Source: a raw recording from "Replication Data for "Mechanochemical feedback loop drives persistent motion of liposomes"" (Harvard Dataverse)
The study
The authors combine purified E. coli MinD and MinE with ATP and cell-sized liposomes on a negatively charged supported lipid bilayer, and image them by confocal microscopy. MinD is an ATPase that binds membranes with ATP; MinE stimulates its ATP hydrolysis and release. Other recordings vary buffer salts, lipid phase separation and the position of MinE's tag.

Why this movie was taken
It is a photobleaching (FRAP) experiment on MinE; a separate file does the same for mCherry-MinD. There are no cells. Only Atto488-MinE is shown (green), on the bilayer seen from above. Default conditions are 2.5 µM MinD, 5 µM MinE-His (20% labelled) and 2.5 mM Mg-ATP; whether they apply here is not stated. There are 50 frames over 481.6 s, about 10 s apart, except 2 s across the bleach, between frames 5 (39.8 s) and 6 (41.8 s). Red circles, drawn throughout, mark measured regions. Circle 3 is thought to be the unbleached reference and the others bleached (inferred from the images); the bottom circle has no visible number. About 0.05 µm/pixel, so the field is about 32 µm wide. This is the authors' rendered AVI, enlarged 2x, contrast unchanged; MinD and lipid are not shown.

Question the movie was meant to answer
Does MinE fluorescence in the bleached regions change after bleaching, compared with the reference region, and if so how fast and how fully?

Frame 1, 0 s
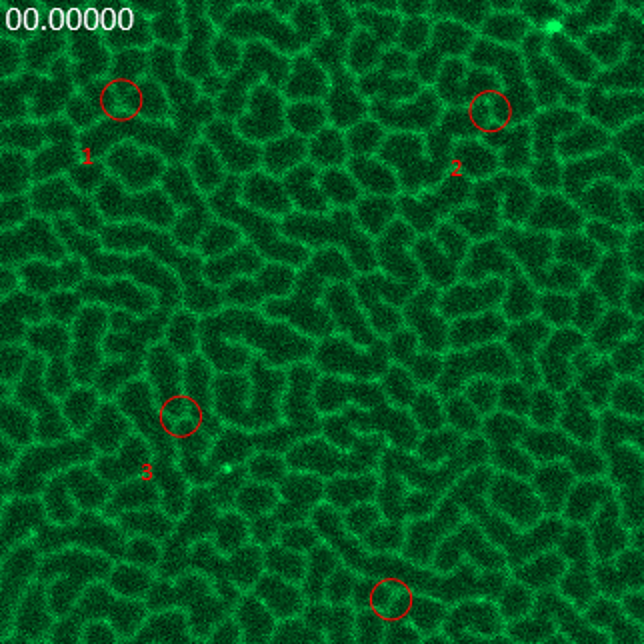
MinE sits on the bilayer as a connected mesh: narrow MinE-rich strands, roughly half a micrometre wide, enclose MinE-poor patches that are mostly 1.5-3 µm across, some rounded and some elongated or winding. The mesh fills the field without parallel wavefronts or spirals, so MinE is in a cellular, labyrinth-like pattern rather than an obvious travelling wave, though one frame cannot show whether it is stationary.

From other work, ATP-bound MinD dimerises and inserts its amphipathic helices into anionic membrane, recruiting more MinD and MinE. MinE then stimulates ATP hydrolysis, MinD leaves the membrane, and nucleotide exchange in solution readies it to bind again. MinE can linger briefly on the membrane and rebind neighbouring MinD. Such cycling can sustain patterns while individual molecules turn over. MinD is not shown here; the MinE-poor patches may be MinD-rich domains edged by MinE, but that is a guess.

Bleaching will test whether this mesh is a fixed protein deposit or a steady state with continual exchange. All the circles, about 2 µm wide, include MinE strands and are still unbleached, with brightness similar to their surroundings. Returning fluorescence would mean unbleached MinE had entered, from solution or along the membrane.

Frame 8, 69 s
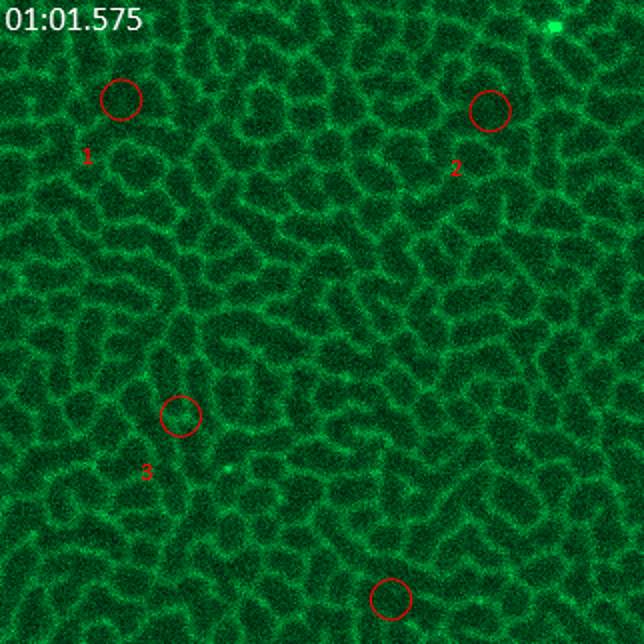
The Atto488-MinE in the mesh is being replaced only slowly. By the clock, the bleach falls between 39.8 and 41.8 s, when the strands inside circles 1, 2 and the bottom circle drop to about the level of the MinE-poor patches. By 61.6 s, about 20 s later, the bleached circles have regained less than a tenth of what they lost, while the strand junction in circle 3 persists, supporting its role as the reference. Little unbleached MinE has yet entered from solution or along the strands. MinD behaves very differently: in the companion recording of mCherry-MinD, from a separate bleach, bleached spots regain half their loss in about 7 s. A MinD–MinE complex that simply stays together would not explain this contrast, so MinE probably outlasts individual MinD molecules on the membrane. Loss of MinE binding sites through light damage could also delay the return.

Outside the circles, most strands keep their places for the whole minute, with only a few local bends and reconnections. The pattern is therefore nearly stationary, resolving the earlier doubt.

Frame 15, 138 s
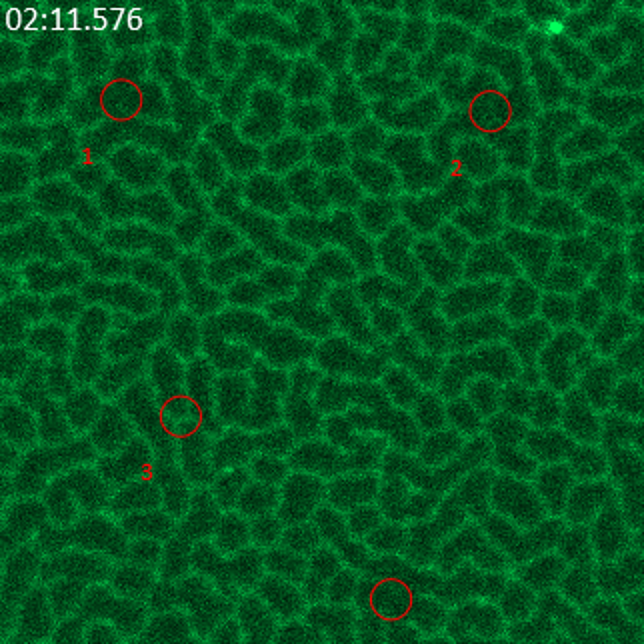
Fresh MinE is now entering the bleached mesh, but slowly: at 131.6 s, about 90 s after the bleach, circles 1, 2 and the bottom circle have regained roughly a quarter of their lost fluorescence relative to circle 3, although no clear strands can be made out in them. A membrane protein diffusing freely at only 0.01 µm²/s should refill a 1 µm radius in roughly half a minute, so MinE is not spreading along the neighbouring strands even at that rate. Slow release and rebinding, or strongly hindered lateral movement, would both fit. Light-damaged binding sites could slow the return but have not abolished it.

Most of the mesh keeps its layout, yet a few strands bend, open or reconnect, joining or dividing MinE-poor patches. The network is therefore not completely rigid. Strands elsewhere look fainter and less sharp, but the mean MinE signal across the field has barely fallen, so this is mainly focus drift rather than MinE loss.

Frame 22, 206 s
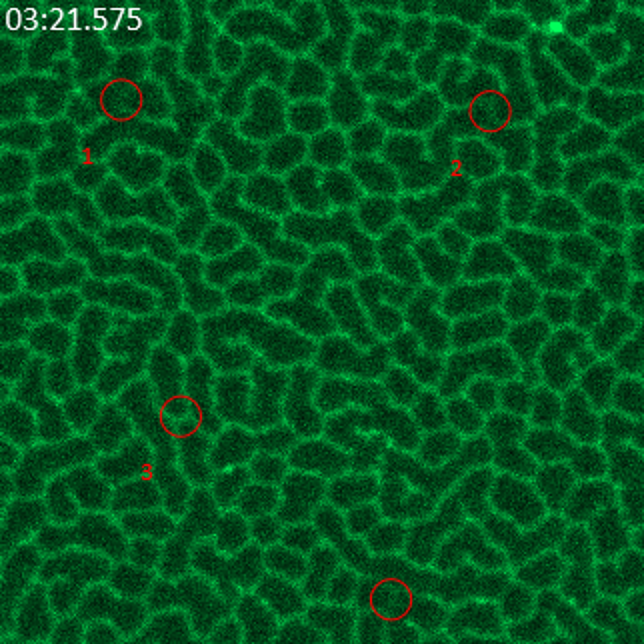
MinE in the bleached mesh has been partly replaced about 160 s after the bleach (clock 201.6 s): the three bleached circles have regained about 40% of their loss relative to circle 3. The strands regain contrast across the whole field in a single frame after staying dim until about 191 s, while the mean MinE signal stays level, so this is refocusing rather than new MinE binding. It makes a useful test. In this sharp view faint strands are beginning to show inside the bleached circles, still far dimmer than the junction in circle 3, so the gain is not just blurred light from outside. MinE therefore exchanges over minutes, by turnover with solution, movement along the membrane, or both.

The network is also tidying itself. Compared with the equally sharp view before bleaching, fewer strands end freely and more MinE-poor patches are fully enclosed, about 170 against 140 across the field. Some free strand ends have evidently met a neighbour and divided large patches, although elsewhere a few patches look joined. MinE boundaries can thus extend or shift while most of the layout stays put.

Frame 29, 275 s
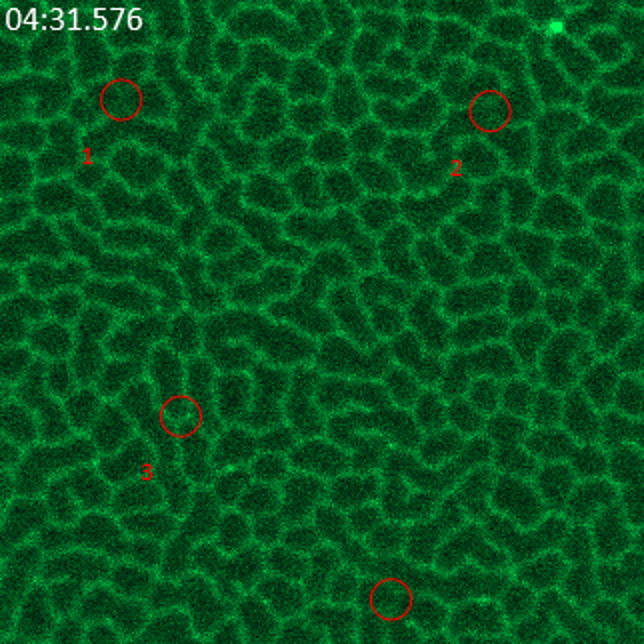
MinE keeps entering the bleached strands while the mesh redraws a few of its boundaries. At clock 271.6 s, about 230 s after the bleach, circles 1, 2 and the bottom circle have regained nearly half of their loss relative to circle 3, though by eye their strands are still weaker than its junction. The exchange is therefore slow rather than absent. The circle centres have gained about as much as their rims, with no clear inward front, so slow swapping with solution probably contributes; the noise is too large to exclude movement along the membrane.

Local remodelling goes both ways. Near circle 3, an upright strand that ended freely inside a U-shaped patch now reaches the far side and closes off a rounded patch. Near the centre, two neighbouring patches now look joined through a gap in the strand between them. A bright, probably aggregated spot stays fixed, so stage drift does not explain this. MinE must move or turn over locally, perhaps as strands shift whole or as exchanging MinE rebinds MinD at a free end. The slight overall softening is mainly focus.

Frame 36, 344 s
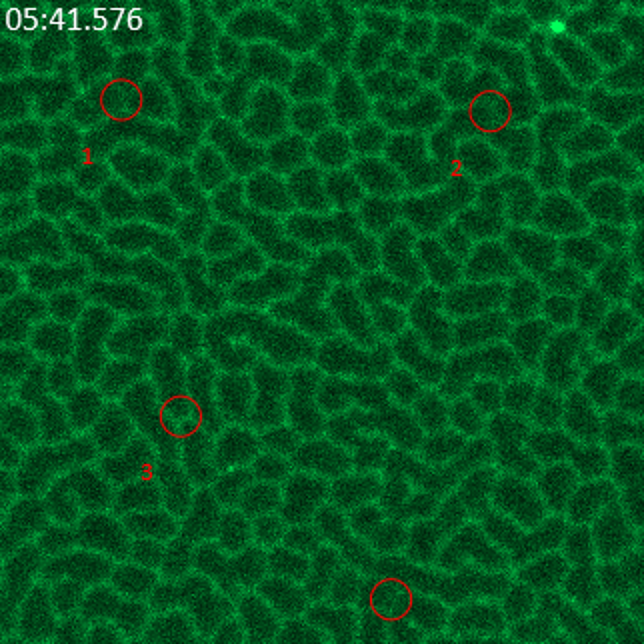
MinE in the bleached mesh has now passed the halfway point of its replacement. At clock 341.6 s, about 300 s after the bleach, circles 1, 2 and the bottom circle have regained about 55% of their loss relative to circle 3, crossing one half some four to five minutes after bleaching. This is far slower than MinD, which regains half its loss in about 7 s in the companion recording. The strand is therefore not a locked MinD–MinE deposit: MinD can probably come and go many times while most MinE stays. In other work, MinE can remain on the membrane after its MinD leaves and bind another MinD (PMC3854456), and it can bridge MinD into larger complexes that reside longer (PMC8490154); either could retain MinE here.

Most MinE-poor patches remain recognisable, so remodelling is local. Near the centre, the hooked strand still ends freely beside a rounded patch, its tip looking nearly closed in one moment and open in the next; that flicker is probably a thin MinE strand near the detection limit rather than real breaking and rejoining.

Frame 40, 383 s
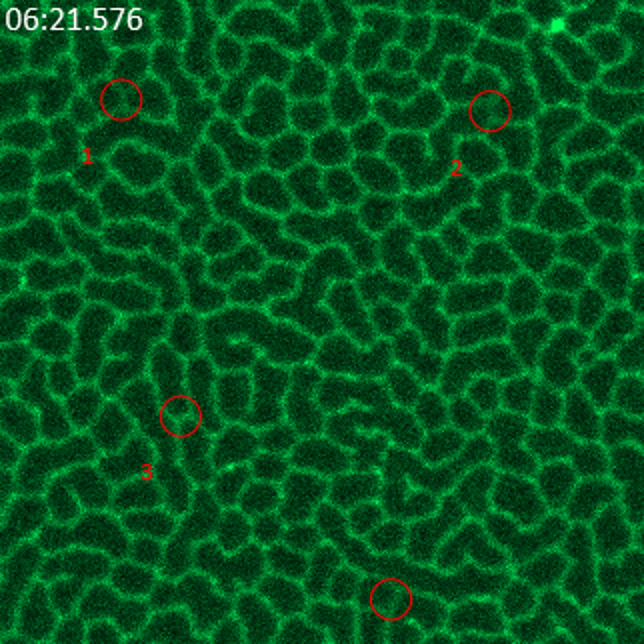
MinE has rebuilt faint but real strands in the bleached circles by about 340 s after the bleach. Strands sharpen across the whole field between clock 371.6 and 381.6 s, after a long slow loss of focus. A jump this sudden and uniform, without a rise in mean signal, is refocusing and not new MinE binding. This second sharp view repeats the test made near 200 s: strand contrast in circles 1, 2 and the bottom circle is now roughly 60-80% of that elsewhere, against 40-50% then, and the circles have regained about 55-70% of their loss. Because contrast has grown between two sharp views, focus cannot explain it, nor can MinE that merely escaped bleaching. Fresh MinE has entered and sorted into strands.

The sharp view also shows that free strand ends have become rarer, down by about a third since before the bleach, although some persist, including the hook near the centre. Large patches have been divided more often than neighbours have merged. Most patches keep their positions, so the mesh holds its form while its MinE is gradually renewed. Widespread destruction of binding sites by the bleach is now unlikely.

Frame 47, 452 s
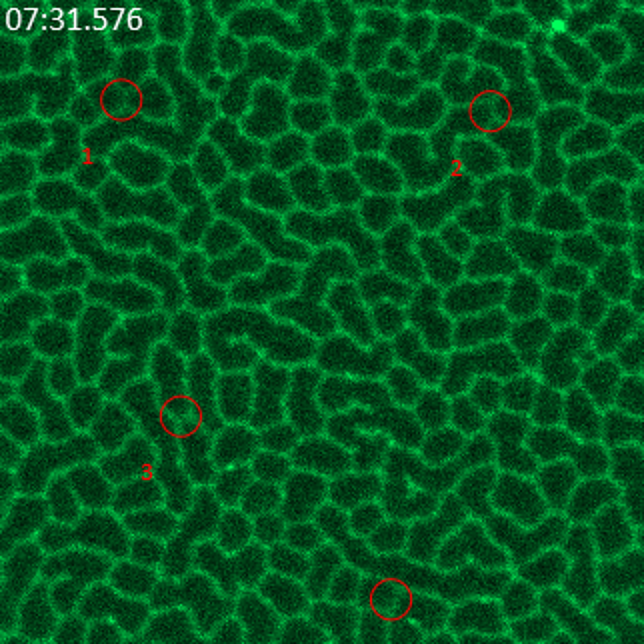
MinE replacement continues, more slowly than at first. At clock 451.6 s, about 410 s after the bleach, the bleached circles have regained roughly 55-65% of their loss relative to circle 3, and recognisable though dimmer strands run through them, least complete in circle 1. Half the loss was regained in about four to five minutes, so most MinE is exchangeable on a scale of minutes; the remainder could be slower MinE, or sites damaged by the bleach.

The network still remodels locally. To the right of centre, a MinE tongue jutting into one MinE-poor patch fades over about 50 s, leaving a short stub and a rounder patch. Its neighbours stay visible, so defocus alone does not explain the loss. MinE there probably detached or merged into the adjoining strand, shortening the boundary as an effective line tension would, though that is a guess. Other free ends, including the hook near the centre and the upright strand below circle 2, persist, so incomplete boundaries can be long-lived and only some are removed.

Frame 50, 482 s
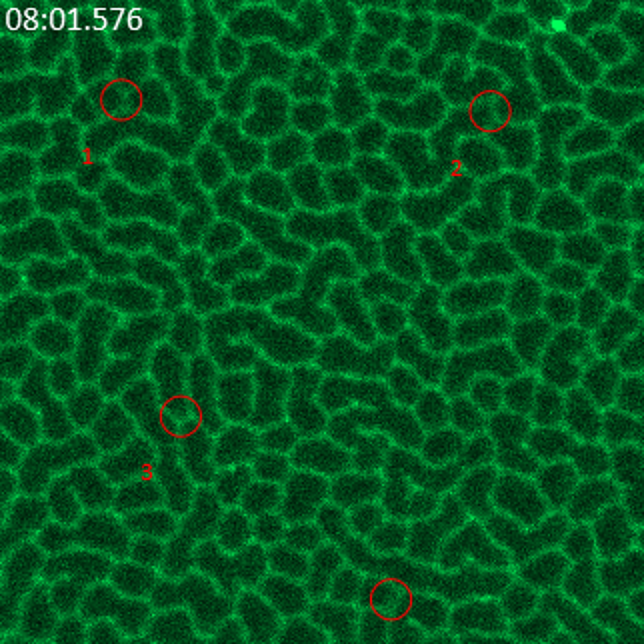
MinE in the bleached mesh ends the recording about two-thirds replaced and apparently still rising. At clock 481.6 s, about 440 s after the bleach, circles 1, 2 and the bottom circle have regained roughly 63-71% of their loss relative to circle 3, and their strands stand out at about 80-90% of the contrast seen elsewhere. The gain is clearest in circle 1, which had lagged. No plateau is reached, so the final mobile fraction stays open. The returning MinE fills the same layout the strands had before bleaching, so what positions them outlasted most of the individual MinE molecules.

The hook near the centre and the upright strand below circle 2 persist, and most MinE-poor patches keep their places. The mesh is therefore a durable pattern whose MinE is renewed over minutes, while MinD in the companion recording exchanges within seconds. Slow MinE exchange alongside rapid MinD cycling fits MinE that rebinds or is held at the boundary as MinD passes through. Light-damaged sites may account for part of the missing third but not for the slow rise itself.

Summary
MinE forms a nearly stationary mesh on the membrane whose labelled molecules are replaced over minutes. From other work, MinD binds membrane with ATP and recruits MinE, which stimulates hydrolysis and MinD release. At 0 s, MinE-rich strands about half a micrometre wide enclose MinE-poor patches, mostly 1.5-3 µm across. Bleaching between 39.8 and 41.8 s darkens circles 1, 2 and the bottom circle to the level of the patches, while the strand junction in circle 3 persists. Fluorescence then returns slowly and steadily, and strands reappear in their old layout. Meanwhile most patches keep their places, but the network becomes more completely closed: free strand ends fall by more than a third and enclosed patches rise from about 140 to 180. Field-wide loss of contrast followed by sudden sharpening, near 200 and 380 s, was focus change rather than MinE leaving and rebinding. In the companion recording MinD recovers half its loss in about 7 s, roughly forty times faster than MinE. The mesh is therefore probably a durable boundary at which MinE lingers while MinD cycles, rather than a locked deposit of both proteins.

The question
Yes: MinE fluorescence in the bleached regions rises, slowly and incompletely. Relative to circle 3, the three circles regain under a tenth of their loss at 20 s after bleaching, about a quarter at 90 s, 40% at 160 s, 55% at 300 s and about two-thirds (63-71%) at 440 s. Half the loss is regained in about four to five minutes. Recovery is still rising at the end, so neither the plateau nor the mobile fraction is settled. Unbleached spots elsewhere give the same answer as circle 3, and blur of the size seen can mimic only about 3%. Strand contrast between the sharp views near 202, 382 and 480 s confirms the rise. Centre and rim recover alike within the noise, which gives no sign of a front moving inward but does not separate exchange with solution from slow lateral movement. Damaged binding sites could limit the final level.

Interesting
1. Returning MinE rebuilds the strands where they lay before bleaching, so the boundary outlasts most of the individual MinE in it. Persistence is fairly certain; its cause is not. Unseen MinD domains or the remaining MinE may hold the place. Two-colour FRAP with a second MinE label, or bleaching half of one strand, would test this and separate exchange along strands from exchange with solution.

2. The mesh closes up over eight minutes: free ends reach a neighbour, as near circle 3, or retract, as with the tongue near 450 s, and large patches are divided. The net trend is fairly certain; an effective line tension or local MinE turnover at the ends is a guess. Tracking both proteins in stable focus, then removing ATP, would show whether it needs energy.

3. The patches are only a few micrometres across, whereas Min waves on flat bilayers typically span tens of micrometres (PMC5473585, PMC8175580); quasi-stationary labyrinths and meshes are also known (PMC8175580). Slow MinE exchange beside fast MinD exchange may favour this finer, stationary scale. The size is clear, the explanation speculative. Varying the MinE:MinD ratio, or using MinE mutants defective in membrane binding, would test it.

